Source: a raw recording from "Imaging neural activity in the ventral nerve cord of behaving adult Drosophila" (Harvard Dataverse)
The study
The authors open the dorsal thorax of adult flies to image nerve cord neurons by two-photon microscopy while the tethered animal moves on an air-supported ball.

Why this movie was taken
It is one of many trials recording Moonwalker Descending Neurons (MDNs), named because artificial activation in earlier work made flies walk backwards; their natural activity was unknown. Behaviour is spontaneous apart from an air puff at 67.8 s. Left: x-z cross-section of the neck connective, 0.123 µm/px horizontally, depth vertical (scale unknown, spots elongated by the optics). Cyan: GCaMP6s (calcium); red: tdTomato (activity-independent); white: both. Spots are not individually identified and may include other axons; the fly's left/right is unrecorded. Shared shifts or changes suggest tissue motion, which is uncorrected. Right: infrared side view, yellow marking pixels that moved; black outside 0.8-221.6 s. 300 frames, 0.821 s apart, 0-245.4 s; each is a smoothed mean of two scans with one behaviour snapshot, so steps and walking direction are not resolved. No control group.

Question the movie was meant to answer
Does calcium in these axons change over the trial, and how, if at all, does it relate to the fly's movements?

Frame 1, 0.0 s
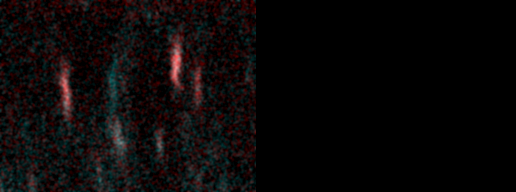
Moonwalker Descending Neurons carry commands from brain to body: their cell bodies sit in the brain, and their axons run through the neck connective to leg motor circuits in the ventral nerve cord. Other work describes two per brain hemisphere, and driving them makes flies walk backward. Spikes travelling down such an axon can open voltage-gated calcium channels; GCaMP6s brightens as calcium binds and fades over a second or more, so it reports bursts of activity rather than single spikes. tdTomato does not depend on calcium, so a GCaMP6s rise without a matching tdTomato rise would suggest activity, whereas shared changes suggest moving tissue. The trial asks whether these axons become active with spontaneous movement or after the air puff.

Here the connective is cut across, so each axon appears as a streak stretched in depth by the optics. Three shallower profiles, one on one side and two on the other, are dominated by tdTomato, consistent with low calcium, though expression also sets this ratio. Two deeper profiles carry both signals, and one between the sides is mostly GCaMP6s; these may be other axons. Without a baseline, one frame cannot show whether any is firing, and behaviour is not yet recorded.

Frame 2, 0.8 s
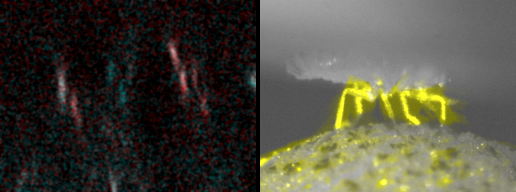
The fly is moving its legs on the ball: legs along the body, together with patches of the ball surface, are marked as having moved, which fits stepping that turns the ball, although its direction cannot be told. The neck connective is probably being pulled by the same effort. The single shallow profile, the opposite pair and the mid-connective profile each appear twice, with the second copy offset in much the same direction and by a similar distance. Calcium cannot reshape tdTomato, so the whole tissue was displaced between the two averaged scans.

The two copies of the single profile are therefore probably the same axon caught twice. In one, GCaMP6s matches tdTomato; in the other it is less than half of it. A shared shift should not change that ratio, so calcium in this axon may be starting to change as the fly moves, although one frame cannot give the order of the two scans. The opposite profiles remain tdTomato-dominated, only slightly above their level at 0.0 s, so shared activation is not yet clear.

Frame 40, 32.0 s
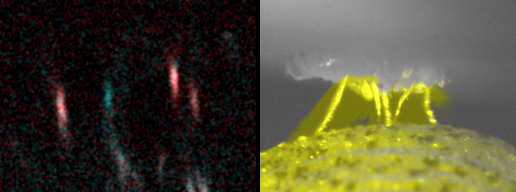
Calcium rose on both sides of the connective as the fly slowed and stopped, kept rising while it stood still, and fell once it moved again. By 1.6-2.5 s, with legs and ball still moving, the ratio of GCaMP6s to tdTomato had about doubled in the single shallow profile and in the brighter one opposite. From 4.9 to 9.0 s the ball was at rest and only one raised leg moved before settling. Calcium nevertheless climbed to its highest level near 8-9 s, about three times resting in both. The weaker neighbour only doubled. A rise during rest cannot be merely the slow sensor's trace of earlier firing, so spiking probably continued without stepping. If these are MDNs, shared brain input probably drove both sides.

Legs and ball moved again from 9.8 s. Calcium fell by 11.5-14 s and was near its resting level by about 15-16 s. A small, brief rise near 26 s, under twice resting, came during vigorous movement, and calcium was low again by 30-32 s. tdTomato did not fade during the main rise, and the mid-connective profile changed little, so tissue motion alone is unlikely. These axons do not follow the amount of movement; they may follow a particular action, direction or state, which one event cannot establish.

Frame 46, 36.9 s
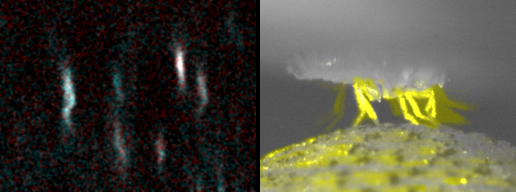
The axons on both sides of the connective probably fired a second, stronger burst while the fly was already moving. GCaMP6s stayed low through 32.8 s, climbed clearly by 34.5 s and peaked near 35.3-36.1 s, when the single shallow profile became GCaMP6s-dominated and both opposite profiles came to match or exceed their tdTomato. The weaker neighbour took part as strongly as the others: all three reached more than three times their resting GCaMP6s-to-tdTomato ratio. At the peak tdTomato was still present in the profiles and the mid-connective profile did not brighten, so tissue movement, although obvious in the shifting deeper profiles, does not readily explain the rise.

By 36.9 s all three are falling together but remain well above rest, probably through lingering calcium, slow sensor decay or continued firing.

Legs and ball were moving before, during and after the onset, so movement alone is not sufficient. A change in what the legs were doing, perhaps a switch to backward walking, would fit a shared brain command, but direction is unresolved.

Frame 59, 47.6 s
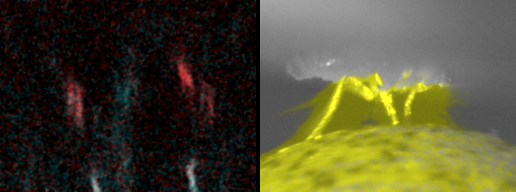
The axons' second calcium burst ended, and they stayed quiet even as the fly moved its legs and the ball more vigorously. At 38.6 s the single shallow profile still carried nearly balanced signals, while the opposite pair was already tipping toward tdTomato. By 40.2-42.7 s tdTomato dominated on both sides, and it still does at 47.6 s. Because tdTomato persists, the axons have not simply left the imaged plane. Calcium was probably pumped out or buffered as spiking stopped, with slow GCaMP6s unbinding stretching the decline.

Ball motion waxed and waned from 38.6 to 42.7 s, almost ceased at 43.5 s, resumed by 44.3 s and filled the visible surface at 47.6 s, all without a calcium rise. These axons therefore do not appear to encode overall movement, and a brief pause does not by itself recruit them. If they are MDNs, silence during forward walking would fit, but direction is unresolved.

The deeper dual-signal profiles jump about and drop out in both channels, which fits the connective shifting rather than firing.

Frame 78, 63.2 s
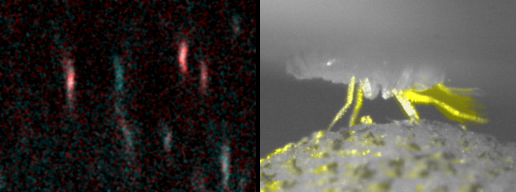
The axons stayed quiet through roughly another 13 s of vigorous leg and ball movement, and no clear burst accompanied its end. From 47.6 to 60.7 s the fly kept its legs moving, with brief easing of the ball around 50-52 s, while tdTomato dominated the single shallow profile and both opposite profiles. Descending axons that simply reported exertion should have filled with calcium here, so this strengthens the case for tuning to a particular action. Sustained forward walking is a plausible reason for MDN silence, but remains a guess.

By 63.2 s the fly has largely stopped turning the ball and instead swings legs at one end of the body clear of its surface, possibly grooming. The single profile has a slightly more balanced core, but a similar one appeared at 52.5 s, so this is not a convincing calcium rise.

The axons bent and doubled during much of the vigorous movement and now run straight, with the deeper profiles back in view, which supports tissue motion as the cause of those distortions.

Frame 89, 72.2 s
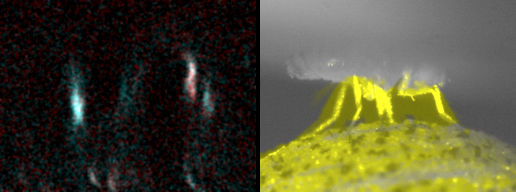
The axons on both sides began a steep burst some 4 s after the air puff at 67.8 s, not at the puff itself. By 64.8-67.3 s the fly stood still and tdTomato dominated all three shallow profiles, so these axons can be quiet at rest. By 68.1 s legs and ball were moving, vigorously by 68.9 s, probably an escape response to the puff, yet calcium stayed low through 71.4 s, when the ball briefly slowed. At 72.2 s, one frame later, GCaMP6s outshines tdTomato in the single profile and in the weaker opposite neighbour, each now over three times its resting ratio, and approaches it in the third.

The axons shifted and bent, but the mid-connective profile did not brighten, which argues against motion alone. In other neurons GCaMP6s typically rises within about 200 ms (PMC5898788), so the delay fits a later brain command better than a direct response to the puff or the start of movement. A switch from fleeing forward to backing up is one possibility; one puff cannot establish that it triggered the burst.

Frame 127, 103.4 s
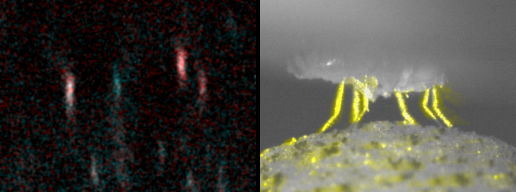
The axons on both sides held high calcium through 77.1 s, and the brighter opposite profile, which lagged at 72.2 s, had caught up by 73.0 s. Continued or repeated spiking over these 5 s is likely, because slow GCaMP6s decay alone would not keep the single profile rising to its peak near 77 s. By 82.9 s tdTomato dominates all three shallow profiles, so firing probably stopped and calcium was cleared within about 6 s.

The fly kept moving its legs, and activity returned only weakly. From 87 to 91 s, while the ball's surface was smeared by fast rotation, the two main profiles rose together to about twice their resting ratio and fell back, probably a small shared burst. Calcium then stayed low through vigorous movement from 92 to 102 s. Fast rotation thus came both with a weak rise and with none, which strengthens the case against a speed or effort signal; a forward run with MDNs nearly silent is possible, but direction is unresolved.

A deeper profile brightens in both channels at 77.1 s and again at 87.8 s, when the shallow axons carry little calcium, which suggests tissue shift. At 103.4 s the ball has slowed and the single profile looks more balanced, with the brighter opposite one slightly up, too little to call a new burst.

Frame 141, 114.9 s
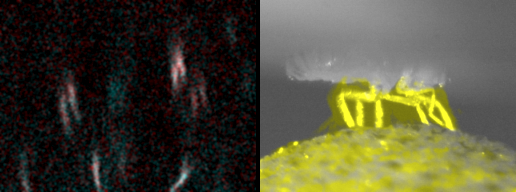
The axons on both sides fired a strong burst while the fly was standing still, and calcium fell as vigorous movement began. From 104.2 to 110.0 s the legs kept one posture and the ball's markings stayed in place. GCaMP6s was rising at 104.2-105.1 s, dominated the single shallow profile by 107.5 s, and peaked around 109-111 s, when both opposite profiles also matched or exceeded their tdTomato. All three climbed together, each to at least three times its resting ratio, the weaker neighbour included. The axons ran straight and the mid-connective profile changed little, so this is the clearest case yet against tissue motion.

Completed backward walking cannot explain a rise during rest, and near 8 s calcium also climbed in a still fly. If these are MDNs, their spiking may not always reach the threshold for stepping, or it may hold back forward walking: in other work adult MDNs contact Pair1 neurons, whose activation makes flies pause (PMC8298091). Bracing or an action out of view is also possible.

Legs and ball stirred at 110.8 s and moved vigorously from 111.6 s. By 113.3-114.9 s calcium had fallen and tdTomato regained dominance, probably because firing stopped; the axons' renewed doubling reflects tissue motion.

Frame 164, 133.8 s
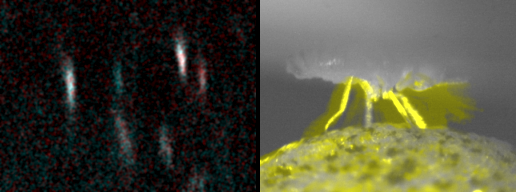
The axons fired again, this time while the fly was already moving vigorously, and both sides rose together. Calcium from the previous burst cleared fully only by 118.2 s (at 114.9 s the profiles were still partly loaded), and tdTomato dominated all three shallow profiles through 126.4 s despite continuous leg and ball movement. At 127.2 s, within one frame, all three at least doubled their resting ratio. The single profile looked GCaMP6s-dominated while the opposite pair still favoured tdTomato, largely because it starts from a higher resting ratio. The brighter opposite profile kept climbing to 133.0 s, and both main profiles remain elevated at 133.8 s. The weaker neighbour rose with the others but fell back from about 130 s.

The mid-connective profile did not brighten, so tissue motion does not readily explain the rise. The shared onset fits common brain input or coupling between the cells; in other work the four MDNs are joined by gap junctions that let them fire together (PMC13001486). Their later courses differ, which could reflect unequal drive.

Activity has now begun during both stillness and movement, so neither state alone predicts it. At 133.8 s the ball seems slower while legs at one end sweep widely, perhaps reaching or grooming, but calcium rose before this.

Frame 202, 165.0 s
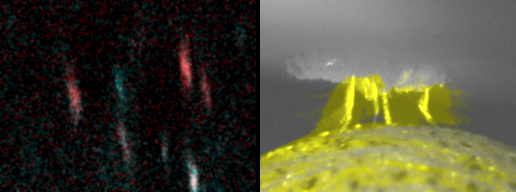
The axons on both sides stopped firing and probably stayed nearly silent for most of the next half-minute, whatever the legs did. Calcium from the last burst had cleared by 138.7 s, when all three shallow profiles were tdTomato-dominated again. That is within 5 s, and fits the end of spiking followed by calcium removal and slow GCaMP6s unbinding.

The fly meanwhile went through several leg postures: legs drawn under the body at 144.4 s, one stretched far out at 149.4 s, near stillness with only one end's leg swinging at 160.0 s, then fast ball rotation at 165.0 s. None came with a clear calcium rise. From 151.8 to 155 s the two main profiles, one on each side, rose to about twice their resting ratio, beginning before the ball slowed at 154.3 s. This is probably a weak, brief shared burst, and it is gone by 157-158 s.

Quiet at 160.0-162.5 s contrasts with the burst during stillness near 107 s, so standing still does not itself recruit these axons. The brightest deep profiles appear under one side, then the other, in both channels, which suggests tissue shift, not firing.

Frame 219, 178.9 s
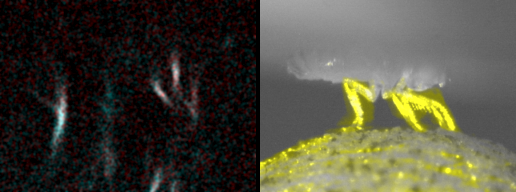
The axons on both sides are firing another burst, which began during movement. From 165.0 to 174.0 s they stayed quiet, with tdTomato dominating all three shallow profiles while the legs stretched out and the ball turned fast, then slowed at 174.0 s. By 176.5 s GCaMP6s matched tdTomato in the single profile and in much of the brighter opposite one. By 178.9 s it dominates the lower single profile, and the weaker neighbour has only partly joined.

The opposite profiles bend and split as GCaMP6s and tdTomato shift together, so tissue motion makes the size of the later rise uncertain. The rise itself was already present in straighter profiles at 176.5 s, and the mid-connective profile did not brighten.

Legs and ball moved vigorously at 176.5 s, then the ball slowed again by 178.9 s with the legs in a new, leaning posture. The brain may issue this command around a change of action, such as braking or reversing, but direction is unresolved, and slowing at 174.0 s came without raised calcium.

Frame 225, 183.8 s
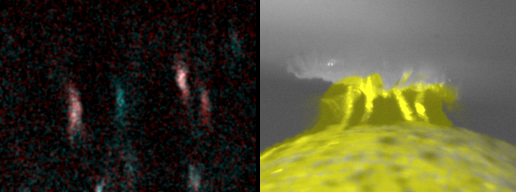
The axons' burst ended over these 5 s, probably just before the fly sped up. GCaMP6s still matched tdTomato or exceeded it in the single profile through 181.4 s, and the brighter opposite profile stayed near balance through 182.2 s, while its weaker neighbour mostly leaned toward tdTomato. By 183.0 s the single profile had tipped back, and by 183.8 s tdTomato dominates all three. The mid-connective profile keeps its GCaMP6s signal, so the loss is not shared by everything imaged.

The legs changed posture from frame to frame while the axons were loaded, with only modest ball motion. Motion grew at 183.0 s, and at 183.8 s fast rotation smears the ball. Because GCaMP6s lags, spiking probably stopped before that. Calcium falling as a run begins recalls 9.8-14 and 111-115 s. Backing up, then running forward, would fit, but direction is unresolved.

The opposite profiles' splitting at 178.9 s resolved by 179.7 s, which supports tissue motion as its cause.

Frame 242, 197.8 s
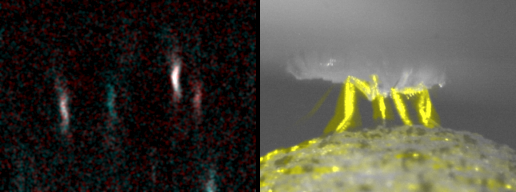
The axons on both sides are probably starting another burst, as a run winds down. GCaMP6s stayed low from 185 to 194 s, with tdTomato dominating all three shallow profiles while the legs kept moving and the ball kept turning. By 195.3 s the brighter opposite profile and part of the single one had become more balanced, and by 197.8 s both carry nearly matched signals. The weaker neighbour remains tdTomato-dominated, barely above rest, so it is the least recruited.

Tissue motion doubled the axons at 192.9 s, and their straightening may sharpen both markers. It should not shift their ratio, however, and the mid-connective profile did not brighten.

The ball was still moving at 195.3 s, and leg and ball motion eased only by 197.8 s, so calcium began rising before the clear slowing. The rises near 1-9 and 103-105 s also came as the fly slowed and stopped, so the command may accompany braking or a change of action. Slowing near 63 and 160 s without a burst shows that it is not sufficient, and onsets in full movement at 127 and 176 s show that it is not required.

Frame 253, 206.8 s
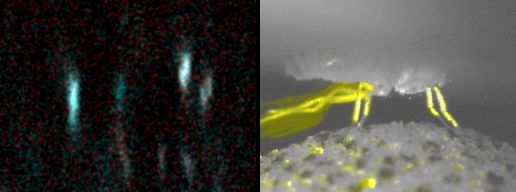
The axons on both sides fired strongly while the fly stood still, and their calcium stayed high once it moved. The small rise near 197.8 s had barely grown by 199.4 s, when tdTomato still slightly led and legs and ball had come to rest. By 201.1 s the single profile was GCaMP6s-dominated in the motionless fly, and by 201.9 s both it and the brighter opposite profile were strongly loaded as the legs just began to stir. The weaker neighbour climbed later, but by 202.7-204.4 s its GCaMP6s exceeded tdTomato too. The mid-connective profile did not brighten, and the axons ran straight during the climb, so tissue motion is unlikely.

Legs and ball moved vigorously at 203.5-205.2 s, when displacement split or bent the profiles. Calcium leading movement fits a brain command that precedes stepping, possibly backward, but direction is unresolved. Unlike near 113 s, calcium did not fall as movement began, and braking cannot explain a climb during stillness. At 206.8 s the ball has nearly stopped and legs stretch out clear of it, with calcium still high, through continued firing or slow decay.

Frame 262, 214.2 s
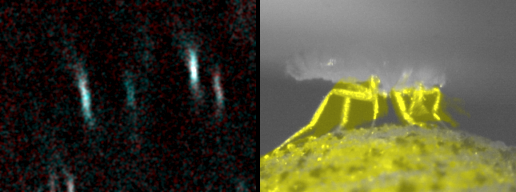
The axons on both sides probably kept firing while the fly stood still, so their command was sustained without visible stepping. The fly set its outstretched legs back on the ball by 208.5 s, then held one posture with the ball still from 209.3 to 213.4 s. Meanwhile, GCaMP6s stayed above tdTomato in the single profile and the brighter opposite one, declining only gradually. Earlier bursts cleared within a few seconds, so sensor decay alone is unlikely to explain calcium still raised some 13 s after the climb near 201 s. The weaker neighbour fell back furthest, to about balance by 212.6-213.4 s, still more than twice its resting ratio.

At 214.2 s the fly suddenly moves its legs and turns the ball vigorously. All the shallow profiles tilt together, which fits the connective being pulled, but neither main profile shows a new rise. As near 107 s, stillness can accompany high calcium: if these are MDNs, their spiking may have been too weak to trigger stepping, or may have supported bracing or readiness to move.

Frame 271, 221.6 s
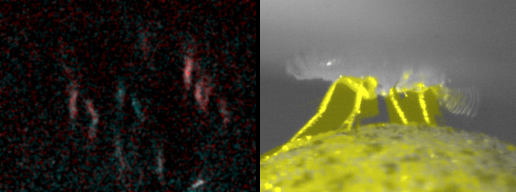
The axons on both sides stopped or sharply reduced their firing as the fly changed from standing to vigorous movement. At 215.0 s the single profile and the brighter opposite one still carried near-balanced signals. By 216.7 s both were tipping toward tdTomato, and by 218.3 s tdTomato dominated all three shallow profiles, as it still does at 221.6 s. The mid-connective profile kept its GCaMP6s signal, so the loss is selective.

Calcium cleared within about 4 s, far faster than its gradual decline during the preceding stillness, which strengthens the case that spiking sustained that plateau.

The legs kept moving throughout, and fast ball rotation at 220.0 s came with low calcium. This sequence resembles 113-115 s: high calcium at rest, then silence in a run. If these are MDNs, the brain may withdraw their command for forward running, but direction is unresolved.

At 221.6 s the shallow and mid-connective profiles are doubled together, which fits tissue displacement between the averaged scans.

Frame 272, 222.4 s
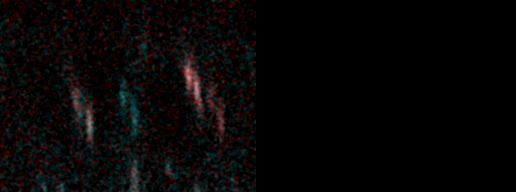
The axon of the single profile may be starting to load with calcium again, while the connective is still being pulled, so the fly is likely still moving although its behaviour is no longer recorded. The single profile, both opposite profiles and the mid-connective one are each doubled along a similar slant. Because tdTomato and GCaMP6s shift together, this fits the whole connective moving between the two averaged scans better than any axon's own response. The deeper dual-signal profiles have also changed place in both channels.

tdTomato still leads in the opposite pair. The lower copy of the single profile and of the brighter opposite profile has a paler, more balanced core, and a shared displacement should not change that balance. Both main profiles are now about 1.7-1.8 times their resting ratio, as in the brief, weak rises near 88 and 153 s, so this may be the start of a calcium rise, but one frame cannot establish a burst.

From here, any calcium change can be described but not tied to what the legs do.

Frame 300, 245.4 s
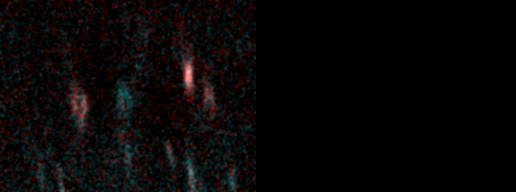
The axons on both sides fired a small burst and then one of the largest of the trial, and fell quiet before recording ended. By 223.2-224.9 s the single profile had risen to balance or slightly beyond, about two and a half times its resting ratio, and the brighter opposite profile about doubled, while the weaker neighbour changed little. At 229.8 s tdTomato dominated all three shallow profiles again, which tissue motion had bent and split. At 233.9 s all three rose together within one frame. The single profile reached balance first only because its resting ratio is higher. From 234.7 s GCaMP6s exceeded tdTomato in all three, reaching about five times rest. The weaker neighbour was clearly included, so its small responses elsewhere probably reflect weaker drive rather than an inability to respond. The mid-connective profile did not brighten comparably, which argues against motion. Calcium was falling by 241.3 s, and tdTomato dominates again at 245.4 s, as expected if spiking stopped.

Behaviour is unrecorded here, so these bursts cannot be tied to an action. Across the trial, these axons fired in largely shared bursts, during both stillness and movement but not in proportion to movement. A backward-walking command remains possible but untested without direction.

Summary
Moonwalker Descending Neurons link the brain to leg circuits in the nerve cord. Spiking lets calcium into their axons, and GCaMP6s reports it with a lag, while tdTomato reveals tissue motion. Three shallow profiles, possibly these axons, alternated between quiet and about nine bursts shared across both sides: near 1-14, 34-38, 72-81, 104-116, 127-134, 176-183, 195-217, 223-227 (weak) and 234-242 s, with brief small rises near 26, 88 and 153 s. GCaMP6s rose three to five times relative to persistent tdTomato in the strongest, while a mid-connective profile did not brighten comparably, so spiking is more likely than tissue motion alone. Calcium usually cleared within several seconds, probably as firing stopped. Some bursts began during movement (34, 72, 127, 176 s); others climbed during stillness (5-9, 104-110, 200-202 s). The axons stayed quiet through long vigorous movement (47-60 s) and at rest before the puff (65-67 s). After the puff at 67.8 s, calcium rose only between 71.4 and 72.2 s, although the fly moved from 68.1 s.

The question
The movie answers this partly. Calcium clearly changes: tdTomato dominates the shallow profiles at 0.0, 63.2 and 245.4 s, whereas GCaMP6s matches or exceeds it in the two main ones at 133.0 and 206.8 s. It does not rise with the amount of movement; if anything the relation is inverse. The single profile's median GCaMP6s-to-tdTomato ratio was 1.15 with the ball still and 0.55 with it in vigorous motion, with a modest correlation to ball motion of about -0.34. Calcium was high in four of six clear pauses and low in the other two (65-67 and 160-162 s), and it also rose during movement. Two later trials of this fly and one of another fly show negative correlations too (-0.2 to -0.7), and the two later trials contain bursts without any puff. Walking direction is unresolved, axon identity is unconfirmed, and one puff without a control cannot establish a response, so backward walking remains untested.

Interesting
First, calcium climbed or stayed high while the fly stood still at 5-9, 104-110, 200-202 and 208-213 s. Descending drive may be too weak for stepping, may support bracing, or may hold back forward walking: in other work adult MDNs contact Pair1 neurons, whose activation makes flies pause (PMC8298091). I am fairly sure of the observation, not the meaning. Graded optogenetic activation with leg-muscle recordings, with and without Pair1 output, could test it.

Second, calcium fell as vigorous movement began at 10-15, 111-117 and 214-218 s, so a running command might suppress these axons. Confidence is moderate for the pattern and low for the cause, because calcium stayed high through movement at 203-205 s. Faster imaging with ball tracking, then brain recordings from these neurons to look for inhibition, would help.

Third, both sides rose together, often within the same 0.8 s frame (34, 72, 127, 176, 234 s), which fits shared input or the gap junctions reported between MDNs (PMC13001486). The single profile seems to lead partly because its resting ratio is higher. The weaker neighbour followed closely in strong bursts and less in weak ones (198, 224 s), perhaps through graded drive. Confidence is high for the synchrony at this frame rate, low for its cause. Labelling axons individually and paired voltage recordings, with and without the gap junctions, would separate these.

